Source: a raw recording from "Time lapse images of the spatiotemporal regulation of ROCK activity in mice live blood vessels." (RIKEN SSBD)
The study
Subcutaneous arterioles of living mice were imaged by two-photon microscopy before and after focal laser ablation, used as a model of vasospasm. Mice expressed FRET sensors for ROCK, ERK or PKA, or a smooth-muscle calcium sensor; some received fasudil, hexamethonium, atropine or PBS.

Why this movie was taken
It is one of several ROCK-sensor recordings from mice given fasudil (ROCK inhibitor; presumably beforehand, dose unknown), alongside control and other drug groups. Top: total sensor fluorescence (structure, not activity). Bottom: FRET/CFP ratio relative to baseline, blue 0.8, green 1.05, red 1.3; higher means more ROCK activity, dim means weak signal, grey means detector saturation. Channel identities are inferred. The sensor is in many cell types, and the ratio is unreliable in burned tissue and flowing blood. One optical plane, 145 x 36 µm, 5.01 s per frame, 0 to 198 s, smoothed, without motion or focus correction. Frames 1-10 are baseline; 11-16 are black (no images). Ablation, possibly several shots, is inferred to fall in this unfilmed gap; imaging resumes at frame 17 (78 s). Saved target, presumably the ablation site: 53% across, 15% down.

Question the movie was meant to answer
With fasudil given, how do the arteriole and its ROCK-sensor ratio compare before and after ablation?

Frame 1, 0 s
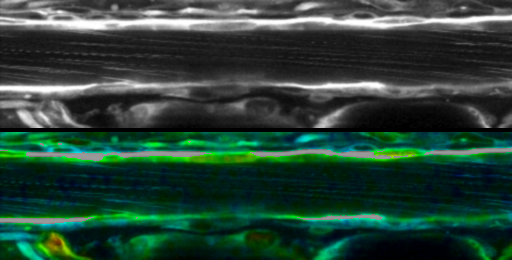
This is a small arteriole in the skin of a living mouse, cut lengthwise by the optical plane. Two thin walls, presumably endothelium wrapped by smooth muscle, enclose a lumen roughly 16 µm wide. Connective-tissue cells lie along one side, and large, dark-centred cells with bright rims, probably adipocytes, along the other.

Smooth muscle sets the calibre. Calcium drives myosin light-chain phosphorylation, while RhoA-activated ROCK restrains myosin phosphatase and so prolongs contraction [PMC8304034]. Fasudil blocks ROCK's kinase activity, so the experiment asks whether a focal burn, presumably aimed at the wall farther from the adipocytes, still raises the sensor ratio and narrows the vessel when ROCK is inhibited.

At this point the arteriole is open, with a nearly even calibre and no local constriction. Blood is flowing, since passing cells smear into fine, mostly lengthwise streaks across the lumen. Readable parts of the wall sit mostly near the baseline ratio, with two spindle-shaped cells in the far wall about 10% higher and a hotter patch outside the vessel. Because the ratio is relative to baseline, it cannot show how far fasudil has lowered ROCK activity. Long stretches of both walls saturate the detector, so activity there cannot be read.

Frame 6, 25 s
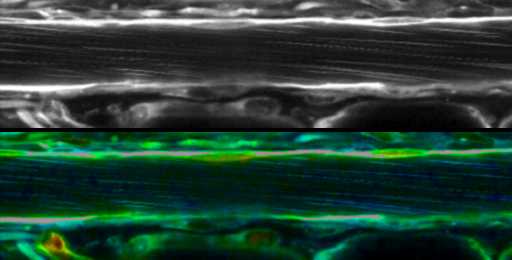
The arteriole holds a steady calibre over these 25 s of baseline, with both walls staying parallel and no segment constricting or dilating. In arterioles generally, such stability means smooth-muscle tone is balanced against blood pressure. Here it shows no obvious spontaneous vasomotion, though 25 s is too short to exclude slow cycles. Flow continues, as new sets of cell streaks cross the lumen in every frame.

The wall farther from the adipocytes looks thicker at 0 s and thinner from 5 s on. The opposite wall hardly moves, so this is more likely a slight change in the optical plane than muscle relaxing.

The ROCK-sensor ratio shows no sustained trend, either in the tissue as a whole or in the oval muscle-like profiles outside the wall. The two spindle-shaped cells in the far wall stay slightly above their neighbours, and the hotter patch outside the vessel also persists. These are probably stable differences between cells, or local signal effects, rather than bursts of ROCK activity.

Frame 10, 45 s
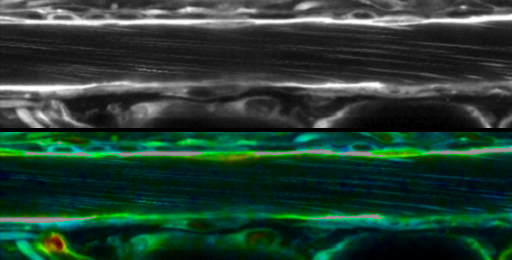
The arteriole keeps its resting tone to the end of the filmed baseline. Its lumen has the same width at 45 s as at 25 s, no segment pinches, and fresh streaks of passing blood cells show that flow continues. This gives a stable reference for judging calibre after ablation.

The far wall broadens at 35 s and thins again by 45 s. The opposite wall barely changes, so tissue is probably shifting slightly through the optical plane, as earlier, rather than muscle contracting. Oval, dark-centred profiles just outside the far wall, present since early baseline and clearer in some planes than others, may be smooth-muscle cells cut across, since these cells wrap the vessel, with dark nuclei; perivascular cells are also possible. Their readable rims sit about 3–7% below the ratio of typical bright tissue throughout baseline, so their own resting value is the fair reference for any later ROCK response.

The two spindle-shaped cells with a slightly higher ratio run lengthwise, which suits endothelium better than muscle. Their ratio, and that of the hotter patch outside, only flickers, so no ROCK response is evident.

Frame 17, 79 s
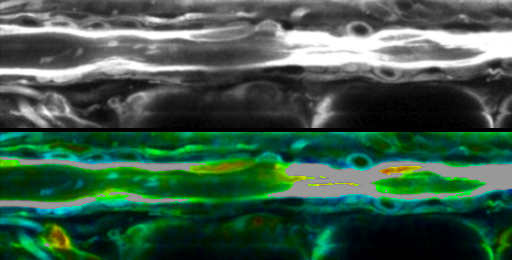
The arteriole has constricted sharply across the unfilmed gap, despite fasudil. Both walls have moved inward, dragging neighbouring tissue with them: adipocytes on one side have been drawn about 4–5 µm toward the vessel, and muscle and connective tissue on the other side the opposite way. Such convergence means muscle contraction, since a shift of focus or position would not pull both sides toward the lumen. The lumen is a third to three-fifths of its baseline width upstream or downstream on one side of the presumed burn. Beginning beside the burn, it closes to a slit, then reopens as a narrow lens. A rounded swelling marks the target, probably injured wall. Long flow streaks have given way to short, cell-like profiles, so blood has slowed markedly.

Some oval cells outside the endothelium are now rounder and thicker, as smooth muscle cut across should be when it shortens, which strengthens that identification. Their rims keep their own resting ratio, giving no sign of ROCK activation there yet. Calcium-driven myosin phosphorylation could cause the spasm with ROCK inhibited, though inhibition may be incomplete.

Both spindle-shaped, probably endothelial cells bulge inward. The one beyond the burn reads about 10% higher than at rest, while the other shows no clear rise. Surrounding wall is saturated, so a wider response cannot be judged.

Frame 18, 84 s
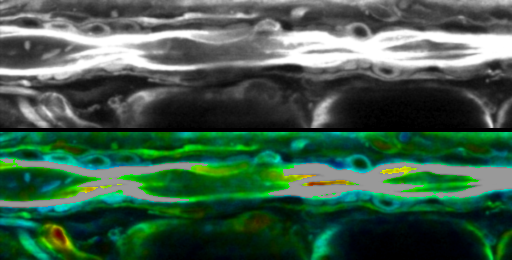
The spasm spreads: about 45 µm from the presumed burn, on the side that was only partly narrowed, the arteriole pinches from roughly 6 µm to almost closed within one frame interval. Both walls converge there while the adipocytes stay about where the first contraction had drawn them, and nearby muscle profiles become rounder, supporting active shortening. Extra folds inside the pinch are probably endothelium crowded together by that shortening.

Beyond the burn, the lens-shaped lumen narrows further and seems cut off from the slit. The segment between the burn and the new pinch stays open, perhaps because injured muscle contracts poorly or trapped blood props it apart. Compact blood-cell profiles suggest flow remains very slow.

Such speed suits calcium entry or electrical signals passed between muscle cells; in rat mesenteric arteries, gap junctions let calcium action potentials spread constriction along the wall [PMC6169741]. Neither is measured here. Most muscle rims stay near their own resting ROCK ratio. The spindle-shaped cell beyond the burn eases slightly but is still above rest. Higher values along the slit border saturated wall and are unreliable.

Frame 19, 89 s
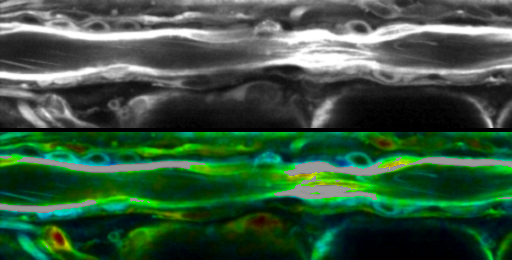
The spasm lets go almost everywhere except beside the burn. The pinch that closed by 84 s has reopened to about 6–8 µm, and the lens beyond the burn has become a lumen of about 9 µm, both still short of the baseline 16 µm. The walls move apart while the adipocytes hold position and the endothelium unfolds and thins, so this is real widening. The spread at 84 s was therefore brief.

Roughly 25 µm of arteriole beside the presumed burn stays tight, its endothelium still folded. Long streaks return on both sides, so blood is moving faster again; a hairpin-shaped streak just beyond the constriction may be cells turning back there.

With ROCK blocked, myosin phosphatase would be free to switch contraction off, which could explain such quick release, but blood pressure forcing the lumen open also fits.

The ROCK-sensor ratio now starts to rise outside the endothelium. A cell beyond the burn, outside the far wall, and a nucleated cell against the adipocytes climb about 10% above baseline, and muscle rims on the adipocyte side gain roughly 5%. This comes as the vessel opens, not as it tightens, so it may be a delayed injury or stretch response; movement of tissue through the plane could add to it.

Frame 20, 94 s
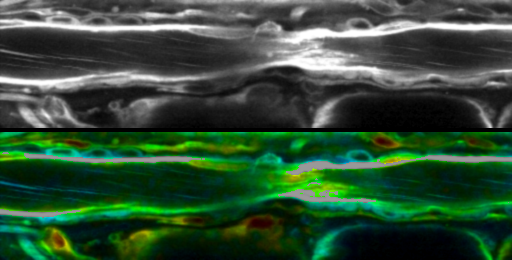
The arteriole keeps relaxing, and the remaining spasm is shrinking toward the presumed burn. The former pinch widens from about 6–8 to 11–12 µm, and the lumen beyond the burn from roughly 9 to 11 µm, still short of the baseline 16 µm. Oval muscle profiles along the far wall flatten as the wall moves outward, as relaxing or stretched muscle should, and the adipocytes that the contraction had drawn in spring back by 1–3 µm.

The tight zone loses its end farther from the burn. Folded endothelium opens there, leaving perhaps 15–18 µm crowded beside the injury. Muscle there probably holds calcium longest because damage lets it leak in, though swelling of burned wall could also narrow the lumen. Long streaks now run on both sides and the hairpin-shaped streak is gone, so blood is probably getting through, although no clear channel lies in this plane.

The sensor rise spreads through the tissue around the vessel. The cell outside the far wall reaches about 18% above baseline, connective tissue along that wall about 7%, and several muscle rims a few percent above their own resting values, while a nearby adipocyte rim does not change. ROCK may therefore be turning on despite fasudil, although another kinase acting on the sensor would look the same. Higher values in the folds border saturated, possibly burned wall and remain unreliable.

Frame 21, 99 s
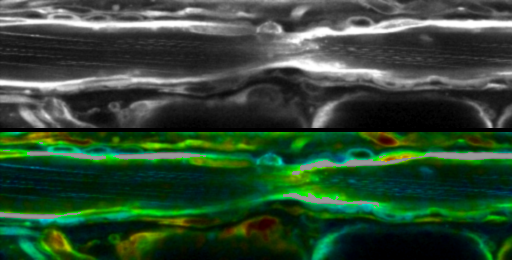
The spasm keeps releasing, and now the tight zone beside the burn gives way too. Folded endothelium that filled the lumen at 94 s has largely drawn back against the walls, leaving only a short neck, roughly 10 µm long and about 5-6 µm wide, filled with hazy signal. Elsewhere the lumen reaches about 13 µm on both sides, still short of the baseline 16 µm.

Oval muscle profiles along the far wall flatten further and the adipocytes settle back a little more, so the muscle is lengthening again, either by relaxing or under pressure. Fine rows of lengthwise streaks fill both sides, so blood is probably passing through the neck, though their broken pattern gives no speed.

Most higher ratios in the folds vanish as the folds open, which suggests that crowded, overbright tissue caused them rather than ROCK. Outside the endothelium the sensor rise continues: the cell beyond the far wall and the nucleated cell against the adipocytes stand 15–20% above baseline, and muscle rims average about 5% above their own resting values. Readable muscle therefore shows its higher ratio while it lengthens, so this signal cannot have caused the earlier narrowing. The spindle-shaped cell beyond the burn stays about 5% above rest.

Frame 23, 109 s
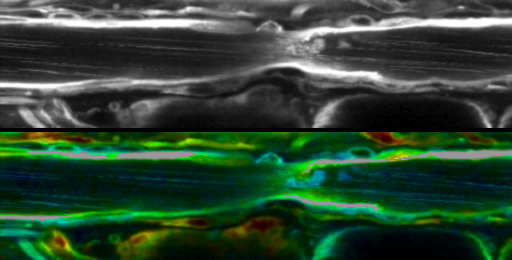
A clump of blood cells now sits in the lumen beside the presumed burn, while the arteriole widens further around it. The clump is granular, lobed and about 10 µm long. It is absent at 104 s and present at 109 s, with a smaller separate piece farther along. Its low ratio resembles that of the passing cell streaks rather than the wall's, so platelets, perhaps with a leukocyte, are more likely than shed endothelium. Injured endothelium commonly exposes collagen, which platelets grip, but one frame cannot show whether the clump is attached or passing through.

The neck has opened to roughly 8 µm and the lumen elsewhere to about 14-15 µm, near the baseline 16 µm. The endothelium and muscle profiles lie flatter, consistent with continuing release of the spasm. Long streaks pass alongside the clump, so it does not block flow.

The sensor response outside the endothelium levels off, with the cell beyond the far wall about 20–25% above baseline, the nucleated cell by the adipocytes about 15% above, and muscle rims about 6% above their own resting values. The spindle-shaped cell beyond the burn dips toward its resting ratio.

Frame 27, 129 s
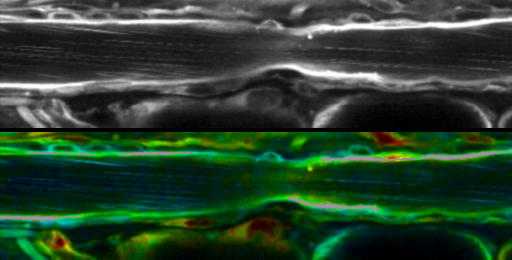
The arteriole has almost finished relaxing, leaving only a shallow waist at the presumed burn. By 129 s the lumen is about 14-16 µm away from the burn, close to baseline, and about 9-10 µm at the waist. Endothelium there loses most of its hazy fold and flattens. The adipocyte-side wall still bulges inward, so some muscle may remain contracted, or injured wall may be swollen.

The 109 s clump is gone by 114 s, so it was passing or only weakly held, and no lasting thrombus has formed so far. A tiny granule stays fixed to the far wall from 114 s. It sits where the fold's tip was at 109 s and lacks the clump's low ratio, so damaged endothelium is likelier than a platelet. Long streaks run throughout, so flow continues.

The sensor rise persists although the spasm is nearly over. The cell outside the far wall stays about 25% above baseline, the nucleated cell by the adipocytes about 15%, and muscle rims about 6% above their own resting values. High readings with a relaxed vessel suggest that what the sensor reports here is not simply contraction. The spindle-shaped cell beyond the burn drifts up slightly, although adjoining saturated wall makes this value uncertain.

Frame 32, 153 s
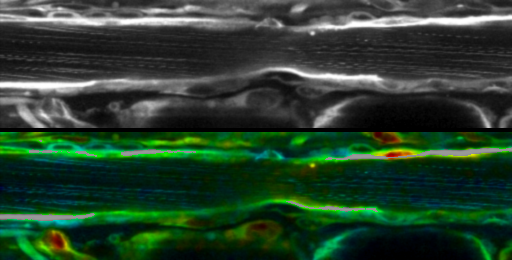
Platelets now seem to gather briefly on the injured wall and wash away. Small low-ratio specks appear beside the fixed granule at 139 s, become a few rounded bodies along the wall at 144 s, and form a lobed clump about 10 µm long by 148 s. By 153 s it is gone, leaving the granule behind. Growth over about 10 s suggests platelets sticking to damaged endothelium, with flow then tearing them off. The 109 s clump may have been an earlier round of this; streaks continue throughout, so neither blocked the vessel.

The waist opens only slightly, to about 11 µm, and its adipocyte-side bulge persists, so relaxation has nearly stalled there.

The sensor response begins to divide between cells. The nucleated cell by the adipocytes falls to roughly 5–10% above baseline, while the cell outside the far wall stays above 20% and muscle rims hold about 5% above their own resting values. The spindle-shaped, probably endothelial cell beyond the burn reaches about 1.2, its highest ratio since relaxation, at 153 s, but the whole far wall broadens then, so an optical-plane shift may contribute.

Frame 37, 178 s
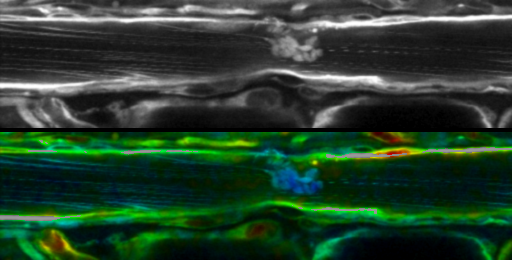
Platelets are probably gathering again on the injured wall, this time into the largest clump yet. After the wall is nearly bare at 158 s, a few low-ratio granules cluster at the presumed burn from 163 to 173 s. By 178 s a lobed mass about 15 µm long projects into the lumen, made of rounded bodies roughly 2–3 µm across, which suits platelets. A granular strand links it to the wall at the burn, so this material is a likelier anchor for it than the fixed granule farther along. Such rapid enlargement suggests recruitment from blood, though part of the clump could have moved into the plane.

The clump fills perhaps two-thirds of the waist, but streaks continue past it, so blood still flows. The waist and its bulge barely change, so the obstruction is adhesion, not renewed spasm.

Muscle rims stay about 5% above their own resting ratio without rising further. The cell outside the far wall remains high while the one by the adipocytes keeps falling. The spindle-shaped cell beyond the burn stays high throughout, weakening a momentary plane shift as the explanation, although saturated wall still limits confidence.

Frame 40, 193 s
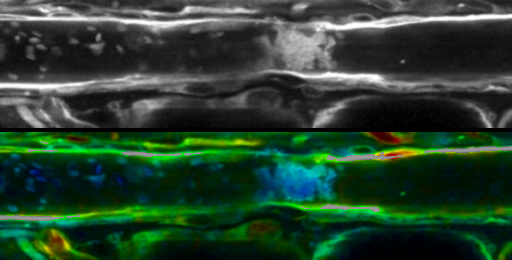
A platelet plug now apparently blocks the arteriole. By 183 s the clump spans the waist from wall to wall and is about 20 µm long, and the flow streaks give way to separate cell profiles, so blood has almost stopped. Cells, including one leukocyte-like profile, linger on the side away from the spindle-shaped cell while the other side nearly empties. Together with dim material building up on the crowded face, this suggests that the crowded side is upstream. Sparse specks beyond the plug leave a slow leak, or a gap outside this plane, possible.

From 188 s the plug hardly lengthens, but its rounded bodies merge into a denser mass, probably activated platelets spreading and packing together. Their ratio climbs slightly by 193 s yet stays well below baseline; modest ROCK activation or changing signal mixture could explain it.

The waist keeps its width, so adhesion, not spasm, stops the blood. Muscle rims stay slightly above their own resting ratio and do not rise further as flow stops.

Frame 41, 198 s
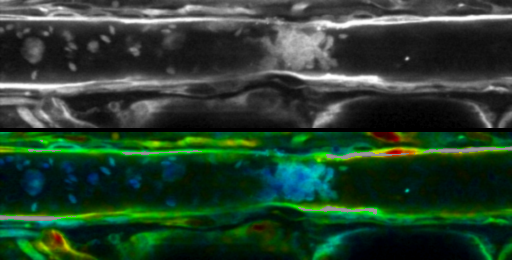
The platelet plug holds to the last frame. It still spans nearly the whole waist at about 20 µm long, and its lobes only shift slightly, so growth has stalled. Cells on the presumed upstream side are sharp and rearranged. They include small spindle- or disc-shaped profiles, probably platelets, and a round cell about 7 µm across, probably a leukocyte. Beyond the plug the lumen stays almost empty; a bright speck there moves only about 1.5 µm, if it is the same one, so blood is nearly stagnant.

The plug's ratio does not climb further, so the small rise at 193 s is not a supported ROCK response.

The waist keeps its width. Under fasudil, this arteriole constricted sharply and largely relaxed within about 50 s of imaging resuming, then was blocked by adhesion. The sensor response has outlasted the spasm: muscle rims end about 5% above their own resting values, the cell outside the far wall about 25% above, and the spindle-shaped cell beside saturated wall remains high, while the cell by the adipocytes is almost back. Crediting fasudil with the quick release needs the control recordings.

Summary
Smooth muscle sets arteriole calibre through calcium-driven myosin phosphorylation, which ROCK prolongs by restraining myosin phosphatase. From 0 to 45 s the arteriole held a steady lumen of about 16 µm with brisk flow.

By 79 s, after the unfilmed gap, it had constricted to a slit beside the presumed burn and to a third to three-fifths of its calibre on the other side. Neighbouring tissue was pulled inward, endothelium was crowded into folds, and muscle profiles had rounded. At 84 s a second site about 45 µm away nearly closed, then reopened by 89 s. Release then converged on the burn. By 129 s the lumen was close to baseline except for a waist of about 10 µm, which widened only slightly afterwards.

As the vessel opened, the sensor ratio rose in muscle rims and in connective tissue outside the wall, from 89 s to a plateau near 104 s.

Low-ratio clumps, probably platelets, appeared on or near the injured wall at 109 and 148 s and disappeared within about 5 s. A third grew from 163 s, spanned the waist by 183 s and held to 198 s. Blood nearly stopped, although the waist had not tightened.

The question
The movie answers partly. Calibre is clear: compared with 0 s, the arteriole is severely constricted at 79 and 84 s, mostly reopened at 99 s and near baseline at 129 and 153 s except at the waist. Fasudil therefore did not prevent spasm here.

The ratio did change. Muscle rims kept their resting value at 79 s, then rose about 5% above it by 99 s and stayed there. Connective tissue rose more, up to 25% in one cell, while adipocyte rims hardly moved, so this is not a uniform imaging drift; plane shifts could still account for part of the small muscle rise. The rise followed the spasm's peak, so it cannot have caused it. The most constricted wall is saturated, the earliest response falls in the gap, and baseline normalisation hides fasudil's own effect.

Other recordings give only a hint. One control stayed shut for about 40 s after imaging resumed and another for 15–30 s, depending on the place. Two of three other fasudil vessels reopened within about 5 s and 10–30 s, but the third stayed tight beyond the burn for about 60 s. With so few vessels and gaps of unequal length, a shorter spasm under fasudil is plausible, not shown.

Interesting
1. Probable platelets build up, disappear and finally plug the vessel after calibre has largely recovered, so flow can fail without renewed spasm. I am confident about the plug and moderately about its identity. A similar low-ratio mass forms in one control, so fasudil is not needed for it. Labelling platelets with anti-GPIb antibody would test this.

2. The sensor rises in the tissue around the vessel despite fasudil, and rises in the three other fasudil movies and both controls too. ROCK may be incompletely blocked, or another kinase may act on the sensor: an earlier two-colour ROCK FRET sensor also responded to PKA [PMC11548655], though whether it is the one used here is not recorded. I am confident of the rise outside the vessel, less so of its cause. A non-phosphorylatable sensor and a PKA inhibitor would help.

3. The brief pinch at 84 s, apparently upstream, suggests constriction conducted between muscle cells, which gap junctions allow in rat mesenteric arteries [PMC6169741]. The narrowing is clear, its mechanism a guess; delayed local contraction also fits. Faster calcium imaging, with gap-junction or nerve blockade, could distinguish them.

